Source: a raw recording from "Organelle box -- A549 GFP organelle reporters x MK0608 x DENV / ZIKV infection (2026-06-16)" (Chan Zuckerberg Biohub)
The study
Live A549 human lung adenocarcinoma cells carry one GFP organelle marker and one mCherry virus reporter. Wells are uninfected or infected with the virus matching the reporter, and receive MK-0608 (an inhibitor of viral genome replication) or its solvent, DMSO.

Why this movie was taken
It is one of 16 fields of well C2, dengue virus with DMSO; fields of one well may overlap and are not independent replicates. Comparison wells with this marker are uninfected with DMSO, uninfected with 30 µM MK-0608, and dengue with MK-0608. Top left: GFP-TOMM20 (mitochondrial outer membrane), a maximum projection that may not span the cells' whole depth. Top right: label-free phase, one plane. Bottom left: mCherry pAL40, a dengue infection sensor; from general knowledge, not the record, such sensors are anchored in the endoplasmic reticulum and move into the nucleus once the viral protease cuts them. Bottom right: merge, GFP green, mCherry magenta. Spinning-disk confocal, 0.353 µm per pixel. Only four frames, at 0, 6, 12 and 18 h after the first; filming began a few hours after virus was added (exact delay and dose not given). Cells can move, divide or detach unseen between frames. Fluorescence is reduced in size, with gamma 0.7 and fixed contrast; the brightest parts can saturate. Bleaching, drift and focus are uncorrected. The recording was not chosen for what it shows and may be uneventful.

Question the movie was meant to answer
Do the sensor's location and brightness, the mitochondria, or the cells' shape and number change over 18 h in the dengue-infected, vehicle-treated well, and in which cells?

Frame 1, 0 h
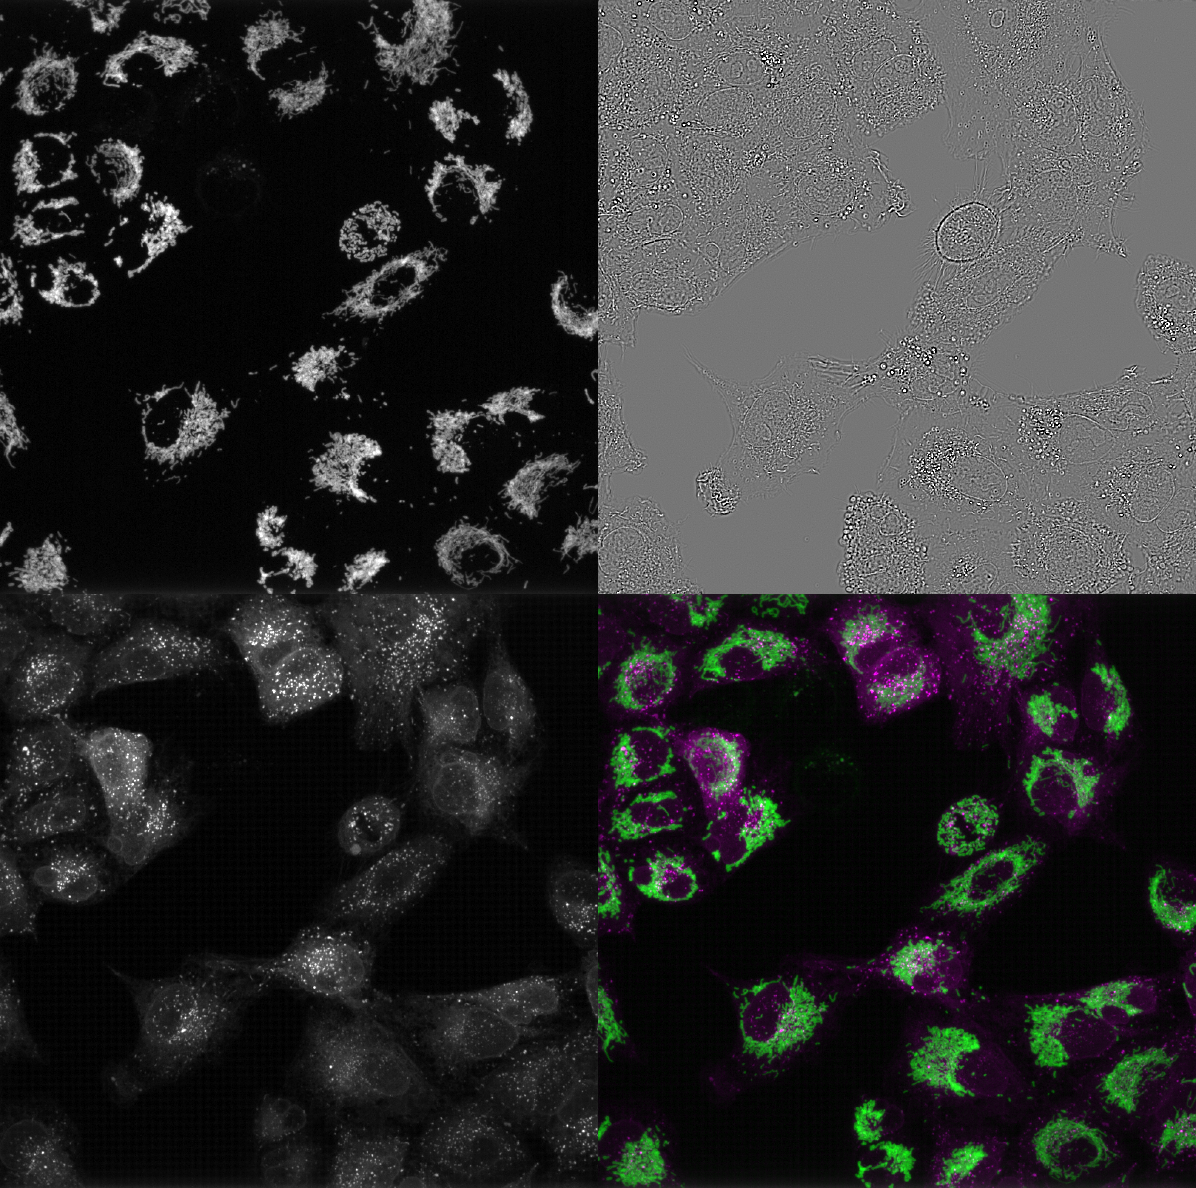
These A549 lung cells are being filmed within hours of meeting dengue virus, without a drug to block its replication. Dengue normally copies its RNA on remodelled endoplasmic reticulum (ER), where its protease cuts the viral polyprotein. The pAL40 sensor is thought to borrow that cut: intact, it stays anchored in the ER; cleaved, its mCherry enters the nucleus. TOMM20 marks mitochondria, which touch the ER and host antiviral signalling, so their shape may also respond.

For now, most cells look well spread and metabolically intact, with thread-like mitochondria gathered around or to one side of the nucleus. The sensor is spread through the cytoplasm, outlines some nuclei and forms many bright puncta; no nucleus clearly outshines its cytoplasm, though a few nearly match it. Widespread cleavage is therefore not evident, as expected if little protease has been made, but infection cannot be excluded. Uninfected cells carry the same haze and puncta, so neither marks infection; the puncta are probably sensor clusters or mCherry persisting in lysosomes. One rounded cell has short mitochondria scattered around a clear centre, probably mitosis rather than death. Many cells already carry refractile vesicles or droplets, and a few nuclei already look two-lobed. At least two cells beside the left cluster barely express TOMM20 and carry almost no sensor, so they cannot report infection. True open space, about a quarter of the field, leaves room for migration and division.

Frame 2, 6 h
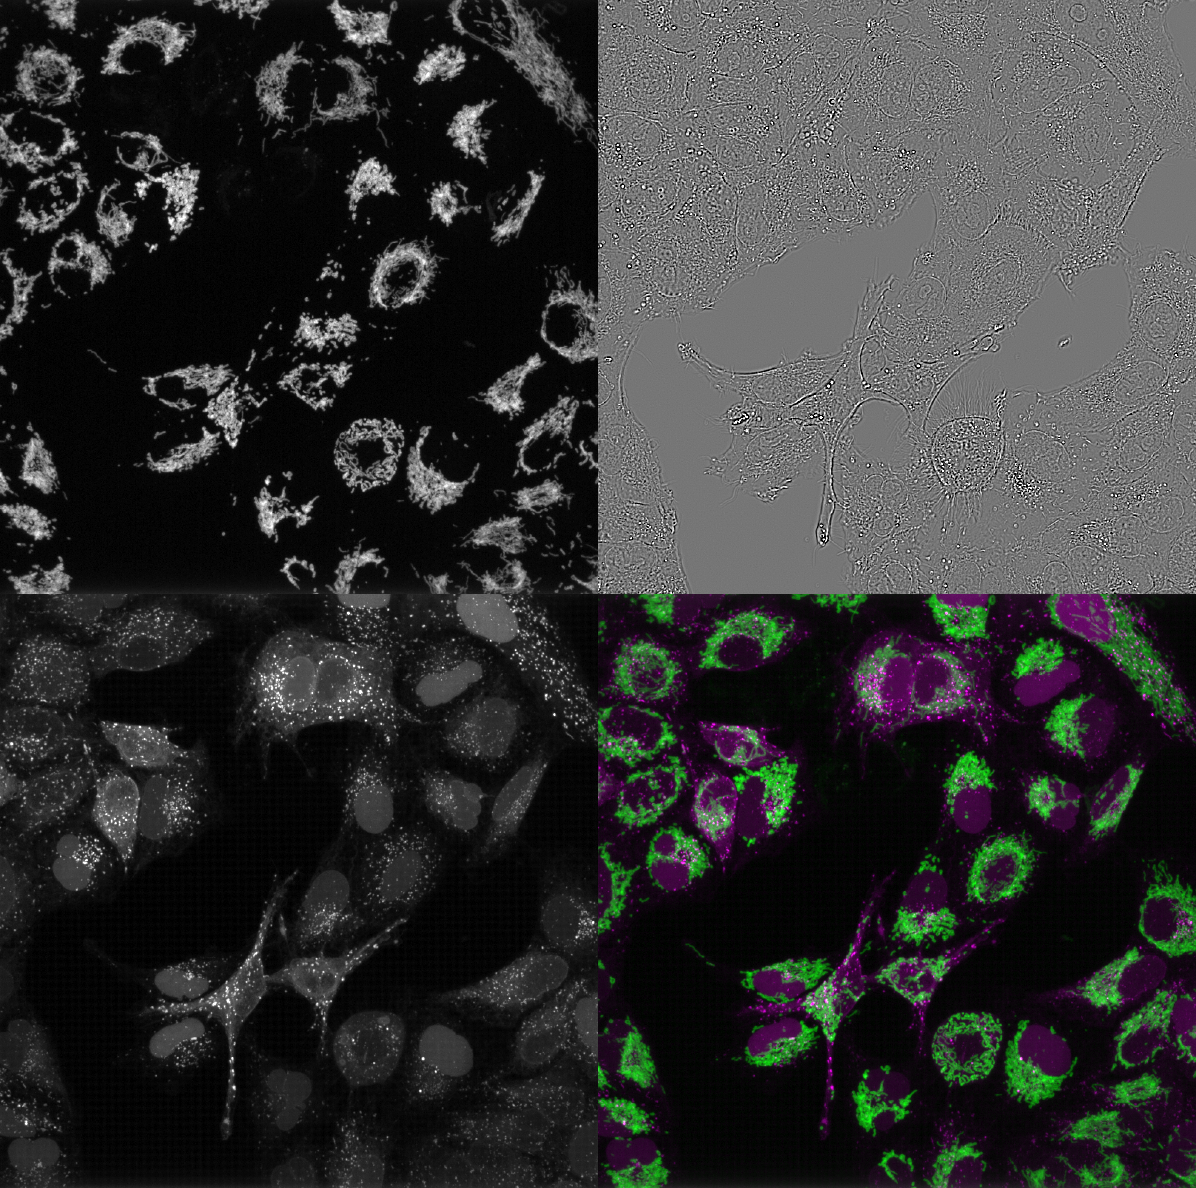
Dengue protease now appears active in roughly half of the sensor-bearing cells. Their nuclei have filled evenly with mCherry and outshine the cytoplasm, whereas none clearly did at 0 h. Probably viral RNA has been translated at the ER and the new protease has cut the sensor's anchor, freeing mCherry for nuclear import. Uninfected cells at the same time point show no such filling, so cleavage without virus is an unlikely explanation. The timing also fits other work with an ER-anchored dengue reporter, whose nuclear entry began about 8 h after infection (PMC9640912).

The response is uneven: two slender cells with long processes in the central gap, much of the left cluster, and several flat cells on the side of the field opposite that cluster keep most sensor outside the nucleus. So do the strongly expressing pair, although one of their nuclei has begun to fill. These cells may be uninfected, infected later, or making too little protease. Puncta persist in both groups, so they do not track cleavage.

Mitochondria remain largely thread-like even around mCherry-filled nuclei, so protease activity has not brought obvious network collapse. The earlier rounded cell is no longer identifiable; another has rounded up on retraction fibres, its mitochondria ringing a clear centre, probably entering mitosis. Cells have moved into the gap, with no widespread loss.

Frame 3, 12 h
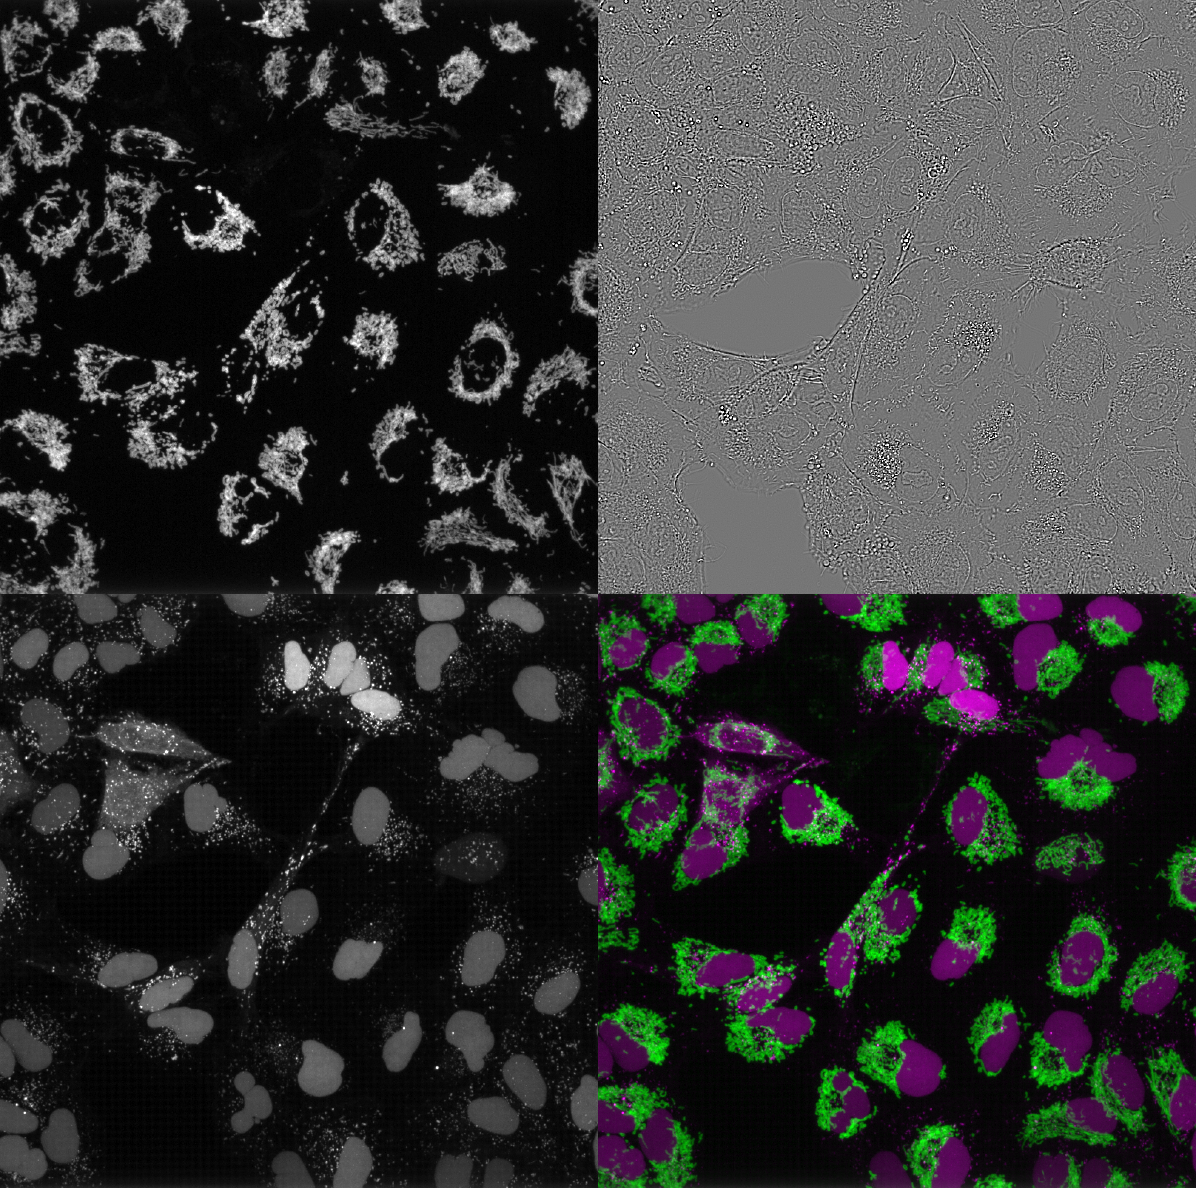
Dengue protease activity has probably extended from about half of the sensor-bearing cells to nearly all. Almost every nucleus with detectable sensor now holds even mCherry while the cytoplasmic haze has faded, as expected if the ER-anchored sensor is being used up faster than it is replaced. Uninfected cells at this time still have unfilled nuclei, which ties the change to the virus. A few cells beside the left cluster express almost no sensor, so their state is unknown.

Four nuclei shine brightest. Three lie where the strongly expressing pair, still rich in cytoplasmic sensor, sat at 6 h. The fourth has long, faint mitochondrial threads like those of the large neighbouring cell whose nucleus was already among the brightest then, so it may be that cell rather than a descendant of the pair. Their brightness probably reflects how much sensor was available, not more virus. A slender cell in the central gap, probably a holdout from 6 h, now has a filled nucleus, so its difference looks like delay rather than escape. A few left-cluster cells still keep sensor outside the nucleus.

Mitochondria remain networked, but many lie compactly beside indented nuclei, and a few cells near the centre have thicker, shorter ones. Refractile vesicles are no more abundant than before, so they give no sign of rising stress. Filled nuclei make lobed outlines easier to see: two are strongly lobed, perhaps after faulty division, but lobed nuclei were present earlier. One dim cell has drawn in on retraction fibres, possibly for mitosis. Cells have filled more of the gap, without obvious death.

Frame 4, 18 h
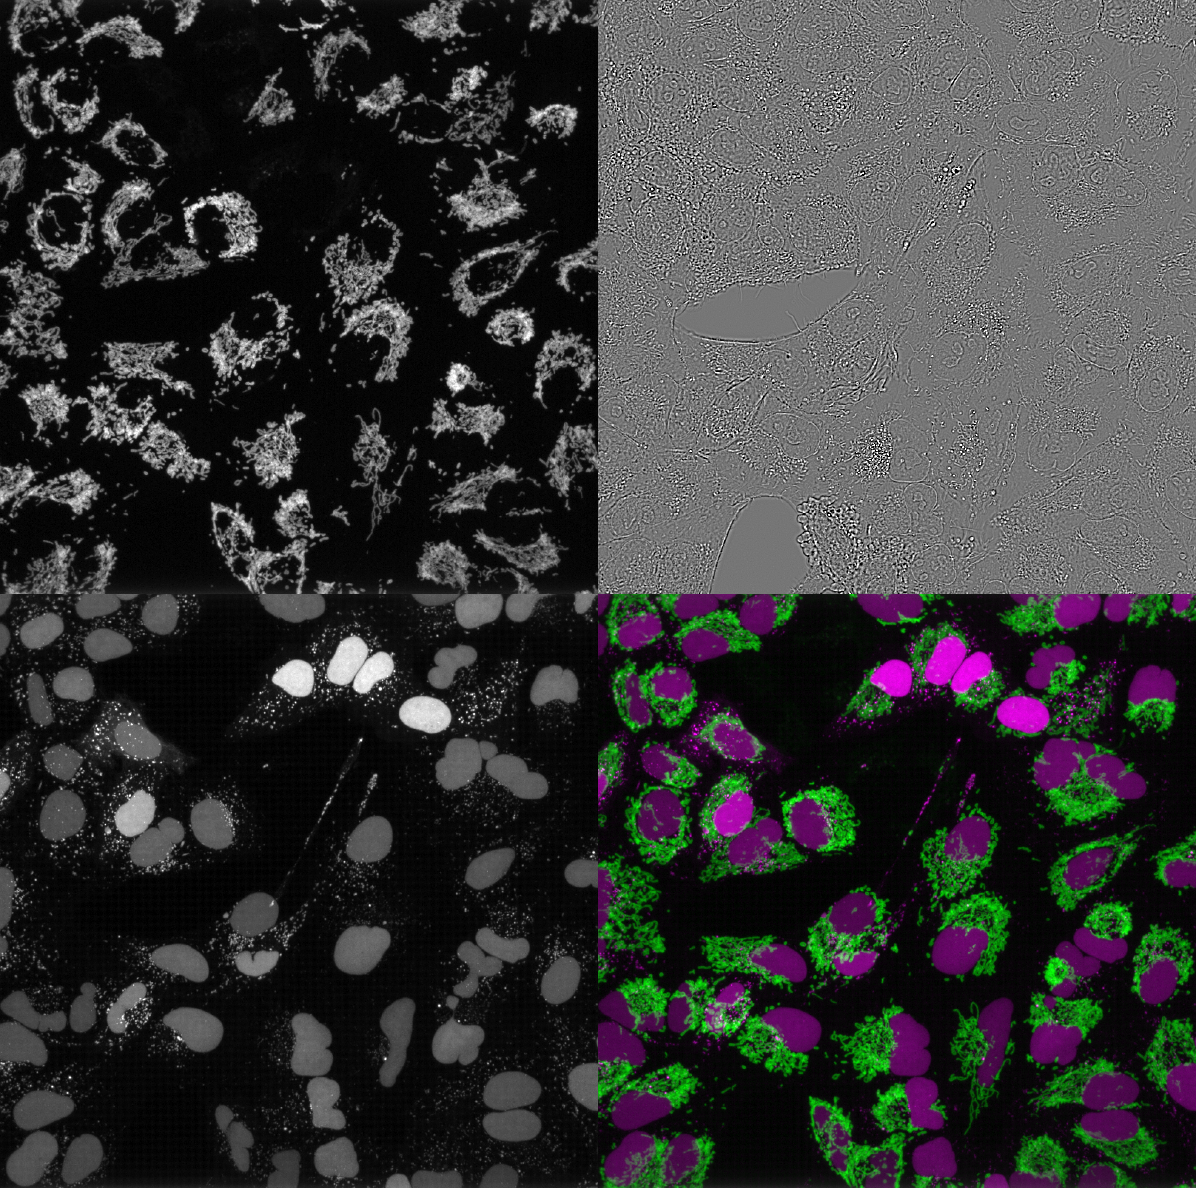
Dengue protease has now apparently reached the last clear holdouts. In the left cluster, the cells that were rich in cytoplasmic sensor at 12 h have mCherry-filled nuclei, one of them bright; one cell still keeps some haze and puncta, as if cleavage is still catching up. The four brightest nuclei have brightened further, probably because newly made sensor is still being cut and imported, though their signal is near saturation. Uninfected cells, with or without MK-0608, still keep sensor out of their nuclei at this time, although their total sensor signal has also risen. Entry into the nucleus therefore goes with virus, while brightening partly reflects continued sensor production. In one field of infected cells given MK-0608, filling lagged and yet reached most nuclei by now, so blocking genome replication seems to delay cleavage more than prevent it.

More nuclei in this field look deeply indented or multilobed. Uninfected nuclei are often indented or lobed too, so pressure from remodelled ER is only one possibility beside crowded organelles, failed division or the normal variety of these cells.

Mitochondria stay largely networked, and shortening near the centre is less marked, so sensor cleavage still precedes any general fragmentation. A few small cells have compact mitochondrial rings. Vesicle-rich cells persist, including one densely packed cell at the edge of a gap, without a steady trend. Cells now cover nearly all of the field, without evident widespread death; uninfected cells close their gaps as well.

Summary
After dengue enters a cell, its RNA is translated at the ER, and the viral protease cuts the polyprotein. It also probably cuts pAL40's ER anchor, sending mCherry into the nucleus. At 0 h the sensor is mostly cytoplasmic, with no clear nuclear excess. By 6 h roughly half of the sensor-bearing nuclei outshine their cytoplasm, and by 12 h nearly all do, while cytoplasmic haze fades. The sensor-rich left-cluster holdouts follow by 18 h, one still partly hazy. A similar ER-anchored reporter in another cell line began entering nuclei about 8 h after dengue infection, reached half-maximum near 14 h on average, and did not move in uninfected cells (PMC9640912). That spread of times suits staggered onset from the starting virus, although later cell-to-cell spread cannot be excluded. Four bright nuclei brighten between 12 and 18 h, suggesting continued sensor synthesis and cutting. Mitochondria remain mostly networked, gathered beside the nucleus in many cells; thicker, shorter ones in a few cells at 12 h are less marked later. Cells spread from covering about 75% of the field to about 97%, without evident widespread death.

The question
Largely answered for the sensor. It moves into nuclei in about half of the reporting cells by 6 h, nearly all by 12 h and the remaining clear holdouts by 18 h. A few cells with almost no sensor cannot be judged. A second field of this well behaves alike, whereas two uninfected fields with DMSO and one with MK-0608 show no nuclear filling through 18 h, so the change goes with virus. In one field of the infected MK-0608 well, few nuclei were filled at 6 h, some at 12 h and most by 18 h: the drug appears to delay cleavage rather than abolish it. Brightness alone is weaker evidence, because sensor signal also rises in uninfected wells. Mitochondria show no field-wide fragmentation, and their overall lengths and widths barely differ over time or clearly from uninfected cells. Spreading, rounding and slender processes occur with or without virus, as does filling of the gaps. Cell number appears to rise, but migration and division cannot be separated. One well per condition, and overlapping fields, limit the certainty.

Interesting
1. MK-0608 delayed the switch by roughly 6 h in the field compared, yet most nuclei still filled. Protease translated from incoming genomes, or incomplete inhibition, could slowly cut enough sensor. Confidence is moderate, from one treated field. Compare switching times across all fields with NS3 and viral RNA levels, including a protease inhibitor and several drug doses.

2. The left-cluster cells that switched late were rich in sensor. Abundant substrate may outlast or mask early cleavage, or infection may begin later. Confidence is low, with few cells, and other holdouts at 6 h were not especially bright. Relate starting sensor level to switching time, and compare NS3 staining and cleaved fraction on immunoblots.

3. Nuclei look more lobed by 18 h, often with mitochondria in the concavity. Flaviviruses can gather ER into large clusters beside the nucleus (shown for Zika, PMC10754076), which might press on it. But lobed nuclei are present at 0 h and in uninfected cells, and mCherry filling makes outlines easier to see, so a viral effect is unproven. Score lobing in all wells with a DNA or lamin stain, and co-stain ER and double-stranded RNA.

